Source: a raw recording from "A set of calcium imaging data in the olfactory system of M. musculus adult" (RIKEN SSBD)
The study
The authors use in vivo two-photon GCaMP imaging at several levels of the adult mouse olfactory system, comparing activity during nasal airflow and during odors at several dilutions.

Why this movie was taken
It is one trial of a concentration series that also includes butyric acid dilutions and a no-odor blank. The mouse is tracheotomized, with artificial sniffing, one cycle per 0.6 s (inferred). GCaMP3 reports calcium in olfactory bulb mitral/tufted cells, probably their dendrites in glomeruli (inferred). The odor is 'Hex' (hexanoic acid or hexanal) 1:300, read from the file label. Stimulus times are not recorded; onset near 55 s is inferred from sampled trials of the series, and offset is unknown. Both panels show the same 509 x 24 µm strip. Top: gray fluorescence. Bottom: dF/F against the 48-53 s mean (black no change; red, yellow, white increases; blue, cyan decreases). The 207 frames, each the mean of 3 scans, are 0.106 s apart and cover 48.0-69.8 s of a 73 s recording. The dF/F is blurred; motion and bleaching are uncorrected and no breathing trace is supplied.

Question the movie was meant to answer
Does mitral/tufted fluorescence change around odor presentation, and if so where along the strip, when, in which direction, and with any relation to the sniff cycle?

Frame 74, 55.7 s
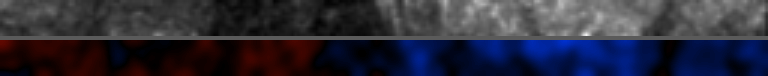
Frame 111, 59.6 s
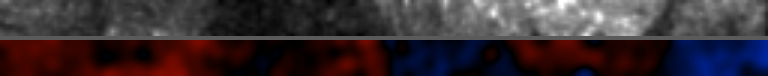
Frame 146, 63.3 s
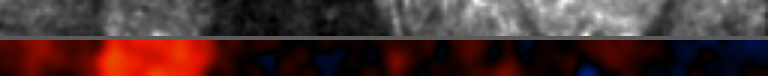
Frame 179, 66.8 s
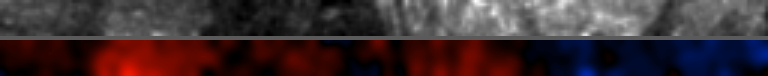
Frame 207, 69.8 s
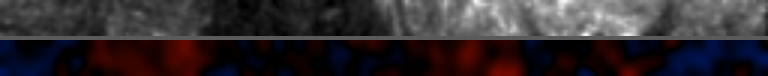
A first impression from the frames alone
Near 62.7-63.3 s several domains change state together, about 2 s after the presumed odor offset. Seen: the end region's deep dimming lifts within one or two frames near 62.7-62.9 s in the kymograph. The neuropil nearer the dim stretch goes from clearly below baseline at 62.9 s to slightly above at 63.3 s. The block is near its strongest signal at 63.3 s, while the far-end tissue has already faded. The earlier notes treat these as separate late responses. Inference: one shared inhibitory source, such as periglomerular, short-axon or granule cell drive, or feedback to the bulb, may have dropped within about one sniff and released several glomeruli. A single sniff of strong common drive, lingering odor finally clearing the nose, or a small focus jump could also do it. The neuropil is below baseline again at 63.6 s, so part of its flip is sniff phase.

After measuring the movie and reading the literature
Post-odor brightening: no evidence of one shared switch
In one trial, three of seven measured patches of a mouse smell centre brightened within one sniff of each other as an odor wore off, but their coincidence was no closer than chance would give and two other patches were already fading, so the movie does not show a single shared switch.

The test that could settle this, comparing recovery times across Hex repeats with valve times, cannot be run: there is one Hex trial and no log. What follows is about that trial.

Seen: near 62.7-63.0 s, 3 of 7 domains step up in their sniff average: the block (+16, z 3.4), the neuropil (+10, z 2.2) and the end region (+7, z 2.6). Both halves of each agree. The first reader's frame-level description is therefore largely right, and my first version wrongly left the block out. The far end and bright block are falling, and the dim stretch does not step. There is no lateral or vertical jump, with controls that work.

The stronger wording, a change of state together, is only partly borne out. The end region recovers less than half its loss, pauses, and finishes about two seconds later; a step fits it 2.83 times worse than a slow ramp. The neuropil's 63.3 s peak is partly a sniff transient, back at -8% by 63.67 s. The block's step is the last of a rise begun near 60.9 s.

Nor is the alignment unusual. Sliding the traces against each other matches it at 38% of lags for three domains and 48% for two. The blank has two joint neuropil-end rises, and one butyric trial has a three-domain rise before odor. Against my reading, this is the only three-domain episode in the Hex movie, and independent ramps of plausible shape produce steps both as close and as large in only 7% of simulations; with equal ramps the figures are 16%, 0% and 0%.

The most likely account (inference, about 65%) is that domains recover separately as odor clears. Butyric responses in the same field start to fall at 60.9-61.6 s, which places the event near the end of washout if the Hex trial used the same timing. Whether the dimming comes from reduced sensory input or bulb inhibition is untested. A shared source for the three domains remains possible at about 15%, and sniff noise at about the same.

Nearest in print, PMC3578271 (opened) reports odor-inhibited signals, including glomerular neuropil, with inhibited signals often returning quickly after odor, and OFF responses. PMC8059884 (opened) found suppressed mitral/tufted signals nearly always paired with suppressed glutamate signal. Recovery after odor is thus known; synchrony would be new but is not established. The presumed source paper could not be read.

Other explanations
1. One shared inhibitory drive to B, E and G drops within a sniff (first reader): about 15%. For: three steps within 0.3 s, both halves of each agreeing; low joint probability in the ramp simulation. Against: lag test P 0.38-0.48; B was above baseline and rising since 60.9 s, so it was not visibly held down; A and F fall; G recovers in Bua300 and Bua8100 while B and E do not rise with it. E-G sniff-to-sniff correlation is 0.11 in the window, but on about nine sniffs, so weak.

2. Sniff transient plus noise: about 15%. For: E's step is only z 2.2, and the blank contains sniff-to-sniff changes of -13.4 in E and -20.6 in B, larger than the event's. Against: E and G remain higher afterwards and end at +1.5 and +0.4% from -10.7 and -18.7%.

3. Movement, focus or laser jump: about 3%. Against: no lateral or vertical shift with working controls; C does not step. Caveat: axial movement was tested only through sharpness and structure.

4. One unusually strong sniff: about 2%. Against: A, C, D and F do not rise.

Dropped from my first version: the claim that E and G onsets differ. E's largest drop, 54.45 s, precedes the inferred onset near 55 s, so it says nothing about odor onset.

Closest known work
Nearest: PMC3578271 (opened in passages): OFF responses and INHIBITED signals in juxtaglomerular cells, and inhibited glomerular neuropil; inhibited signals had slow onset and often returned rapidly to baseline when odor ended. Same: suppressed signals returning after odor. Differs: OGB-1/Fura dyes, not GCaMP3 in M/T cells; the passages read do not test whether several glomeruli recover together. All that would be left as new is such synchrony, and it is not established here.

PMC8059884 (opened in passages): suppressive M/T calcium responses nearly always accompanied by suppressed glutamate signal, little evidence for lateral or feedforward inhibition. Weighs against the shared-inhibition reading in general; recovery synchrony is not treated in the passages read.

PMC6397952 (opened in passages): M/T cells selective for sniff-to-sniff concentration decreases; possible kin of the late rises in A, B and F, but spiking with controlled steps.

PMC7335155 (opened in passages): antagonism in sensory neurons; inhibitory responses noted in OSN glomeruli. Images axons and OSNs, not M/T.

PMC11908152 (abstract only): heterogeneous M/T glomerular responses.

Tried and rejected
Frame shift, sharpness and structure checks: no jump, after replacing a vertical-shift control that failed. Change-point fits with sniff harmonics: poorly constrained for A, B, E and F (widths 0.05-4 s allowed), informative mainly for G. Far-end rise as Hex-specific: rejected, 3 of 3 butyric trials show it at 61.6-62.4 s, with a 13% bump in the blank. First simulations gave only timing weight; joint timing and size now reported. A check failed on syntax and was rerun as a check. Onset comparison of E and G withdrawn.

Processing: dF/F is blurred over 4 um, too little to link domains tens of um apart; three-scan averaging limits timing to about 0.1 s; one-sniff averaging spreads a step over about 0.6 s, so it can blur order within a sniff and create apparent closeness. My values come from the smoothed, gamma-coded gray panel, without detector offset subtraction, so percentages may be off. The 48-53 s baseline gives about nine sniffs, so z and simulation figures are rough, and windows were not corrected for multiple comparison. Bleaching was not corrected; it cannot brighten three domains.

